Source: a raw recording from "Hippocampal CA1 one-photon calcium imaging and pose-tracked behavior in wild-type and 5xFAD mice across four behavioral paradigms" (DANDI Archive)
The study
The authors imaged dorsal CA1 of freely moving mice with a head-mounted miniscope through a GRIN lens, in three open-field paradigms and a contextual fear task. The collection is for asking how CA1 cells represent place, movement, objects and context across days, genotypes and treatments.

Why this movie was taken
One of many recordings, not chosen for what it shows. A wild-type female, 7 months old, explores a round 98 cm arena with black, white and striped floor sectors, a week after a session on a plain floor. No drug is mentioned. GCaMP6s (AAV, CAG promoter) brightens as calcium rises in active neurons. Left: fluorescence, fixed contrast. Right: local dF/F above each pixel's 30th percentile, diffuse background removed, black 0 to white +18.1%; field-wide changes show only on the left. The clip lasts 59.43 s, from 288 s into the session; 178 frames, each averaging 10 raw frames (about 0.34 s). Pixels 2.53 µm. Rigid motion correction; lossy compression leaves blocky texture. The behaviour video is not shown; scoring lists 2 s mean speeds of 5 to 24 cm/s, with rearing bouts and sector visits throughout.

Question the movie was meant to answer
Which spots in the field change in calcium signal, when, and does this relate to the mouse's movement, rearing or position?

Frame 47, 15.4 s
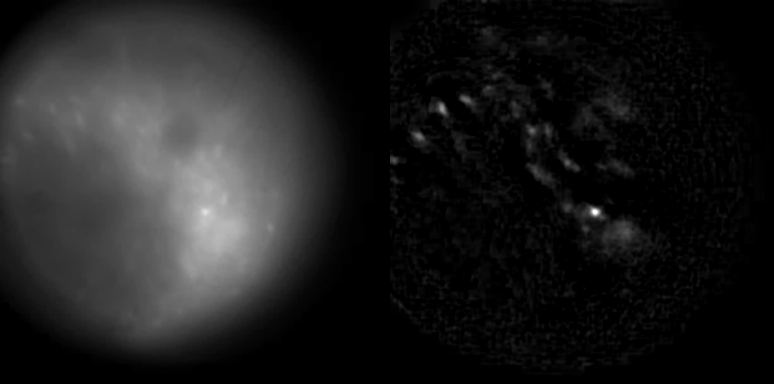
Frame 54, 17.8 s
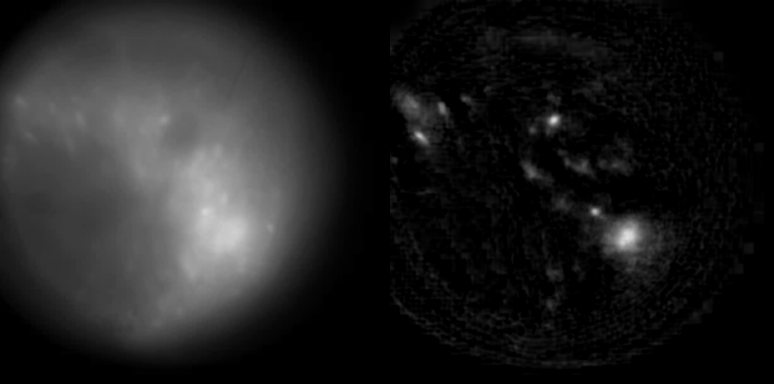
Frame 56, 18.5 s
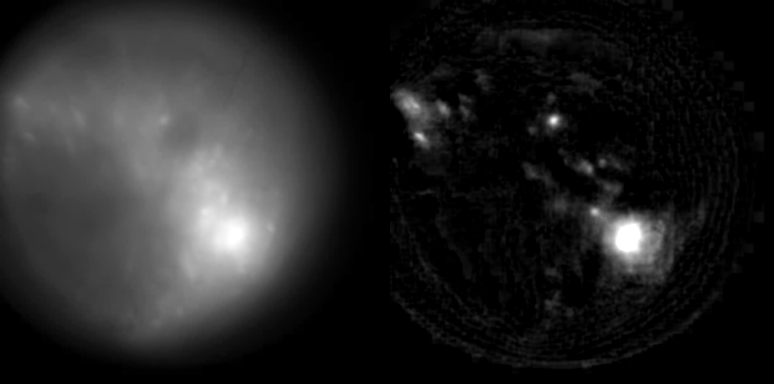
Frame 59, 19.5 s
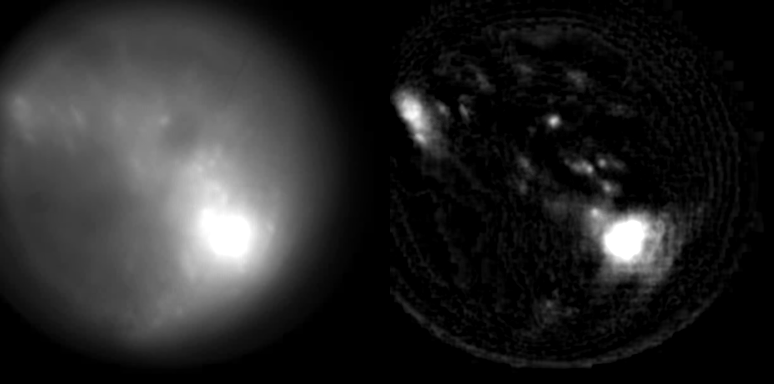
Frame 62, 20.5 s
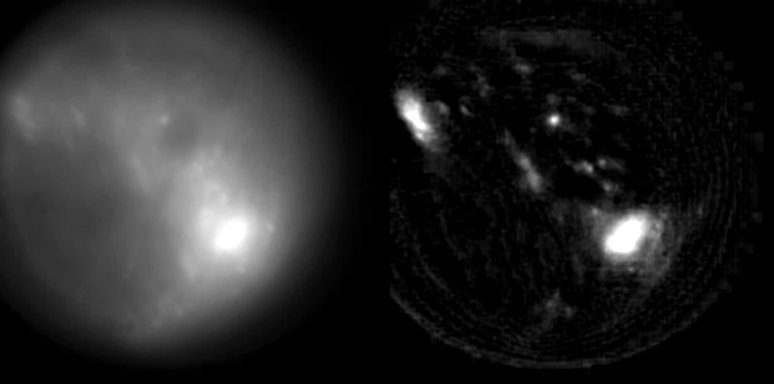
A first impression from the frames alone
One outsized calcium event: slow ramp, sudden surge, round-to-oblique collapse, then a lingering diffuse remnant. Seen: haze appears at about 15 s beside an already saturated soma and climbs for about 3 s. It surges at 17.8-18.5 s until raw fluorescence clips, and its saturated core reaches about 90 µm, against about 25 µm for a compact soma. It shrinks into an oblique ridge and leaves a diffuse patch until about 29.5 s. No other event in the clip matches its size or amplitude, and it does not recur. Inference: several neighbours bursting together, one defocused cell firing very strongly, a glial event (CAG is not neuron-specific), or an abnormal local event. Established: local travelling calcium micro-waves have been reported in hippocampus after AAV GCaMP expression, so an expression-related event is a real alternative to coding. The contact sheets do not show clear travel.

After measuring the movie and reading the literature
Oversized calcium flash, possibly blurred neighbouring cells
For about 13 seconds one blurred patch of a mouse's hippocampus lit up far more strongly than anything else in the minute; it did not clearly travel, and whether it was two neighbouring sources or one remains unsettled.

What the tests could not show comes first. Whether the flash had one source or several is unsettled. A two-footprint fit beats a one-footprint fit, but simulated single sources placed in other stretches of this clip gain similarly, in 6 of 6 runs, and compact somas do too. Cell type, depth and any link to indicator expression are untested.

What is seen is one local calcium flash in 59 s. It rose from about 14 s, jumped over two frame steps at 17.8-18.5 s, peaked near 19.5 s and was nearly gone by 28-29 s. Its peak was at least 73 units, 83% dF/F, nearly twice the next distinct event.

Two parts of the description need correcting. The swelling and shrinking white core is mostly display clipping (frames 56-65): half-maximum width was about 100 µm while faint and 109-116 µm while fading. The neighbouring soma was saturated only in the stretched panel. The round-to-oblique change survives. The centroid moved 20 µm, beyond all 6 single-source simulations (1-15 µm), and the north-east edge brightened by about 4 units while the opposite side dimmed. This favours an added, later north-eastern source, modestly.

Could processing have made it? The image is a one-photon projection through depth, so sources at several depths overlap and one deep cell can look 100 µm wide. Ten-frame averaging hides any order faster than 0.34 s, clipping hides the core, and compression limits texture. None of these creates the rise, and residual motion was at most 0.3 px. The excerpt covers a tenth of the session, so 'does not recur' holds only here.

The wave reading gets little support in this clip: 20 µm net drift, and half-times within about 0.3 s outside the clipped core. One event of 24 broad detections, in 1 of 5 mice, clearly travelled: H14, 82 µm at 8.9 µm/s, R2 0.92, by a rule set after it was seen. That speed is within the 5-25 µm/s of known expression-related micro-waves, but it is narrower than their 200-300 µm.

Rearing overlaps the ramp and surge in 2 of 14 bouts; a shift test gives p 0.067. A distant left-edge patch had a near-identical time course (r 0.92, 0 of 155 shifts), which weighs against a single local front but is one post hoc coincidence.

The nearest paper opened is PMC11265795. What is left as new is at most the single H14 event under another promoter and microscope. For H11 the ordinary reading, strong defocused activity from one or more sources, is best.

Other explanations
One strong defocused cell, with unrelated neighbours added: about 25%. For: near-constant width, decay close to one fading footprint (correlation at least 0.97, frames 66-76), and the simulations above. Against: centroid shift beyond 6 of 6 simulations; underpredicted clip area (47 against 145 px, frame 64). Expression-related micro-wave seen out of focus: about 15%. For: AAV-DJ-CAG-GCaMP6s at about 1x10^13 vg/mL, the nominal titre giving waves in 4/4 and 4/5 mice; west-to-east ramp lag; H14. Against: net drift 20-25 µm; surge half-times all within about 0.3 s where measurable (clipped core not measurable); about 100 µm wide; near-synchronous distant patch. The ramp lag is contaminated by the soma. Glial event: about 8%. CAG is not neuron-specific; the two-frame surge and 2.4 s decay seem quick for astrocytes (general knowledge, untested). Shared input to distant sites or other activity: about 5%. Motion, focus or display artefact for the event itself: about 2%; residual shift at most 0.3 px.

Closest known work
PMC11265795 (eLife 2024, opened by passages), nearest: micro-waves in CA1 after AAV-synapsin GCaMP, 200-300 µm, 5-25 µm/s, plateau-like, two-photon. Same: CA1, AAV GCaMP6s, nominal titre, confined bright patch. Differs: synapsin promoter, two-photon; the main event is about 100 µm and does not clearly travel. H14 matches the speed (8.9 µm/s) but is narrower. Left as new: at most one travelling event in one mouse (H14) with CAG, DJ and one-photon free movement; nothing new is established for H11. PMC4770289 (opened by passages): kainate evokes field-wide flashes and spreading waves in CA1 of freely behaving mice; here no drug is mentioned and the event is local. PMC12933062 (opened by passages): no clustering of CA1 place cells by firing location, which makes a coding cluster less expected. PMC7384547 (not opened): footprint curation.

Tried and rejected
Component-count proof of two sources: withdrawn after simulation and soma controls. Growth and collapse of the core: mostly clipping. Travelling front in the main clip: 20 µm net, 4.8 µm/s fit, R2 0.73, no moving front seen. Radial spread: half-times 18.42-18.69 s (5th-95th percentile). Single-footprint clip area: 1,106 against 1,478 px at frame 59, 47 against 145 at frame 64, weak because extrapolated into clipped pixels. Optical ghost: ratio varies. Rearing: p 0.067. Recurrence at the same place in the earlier session: fields register (shift about 5 px, correlation 0.54) but that event is elsewhere. Centroid tracking is unreliable in crowded fields: H13 and H07 hop between cells. The travel thresholds were chosen after seeing H14. Projection and excerpting: see report.

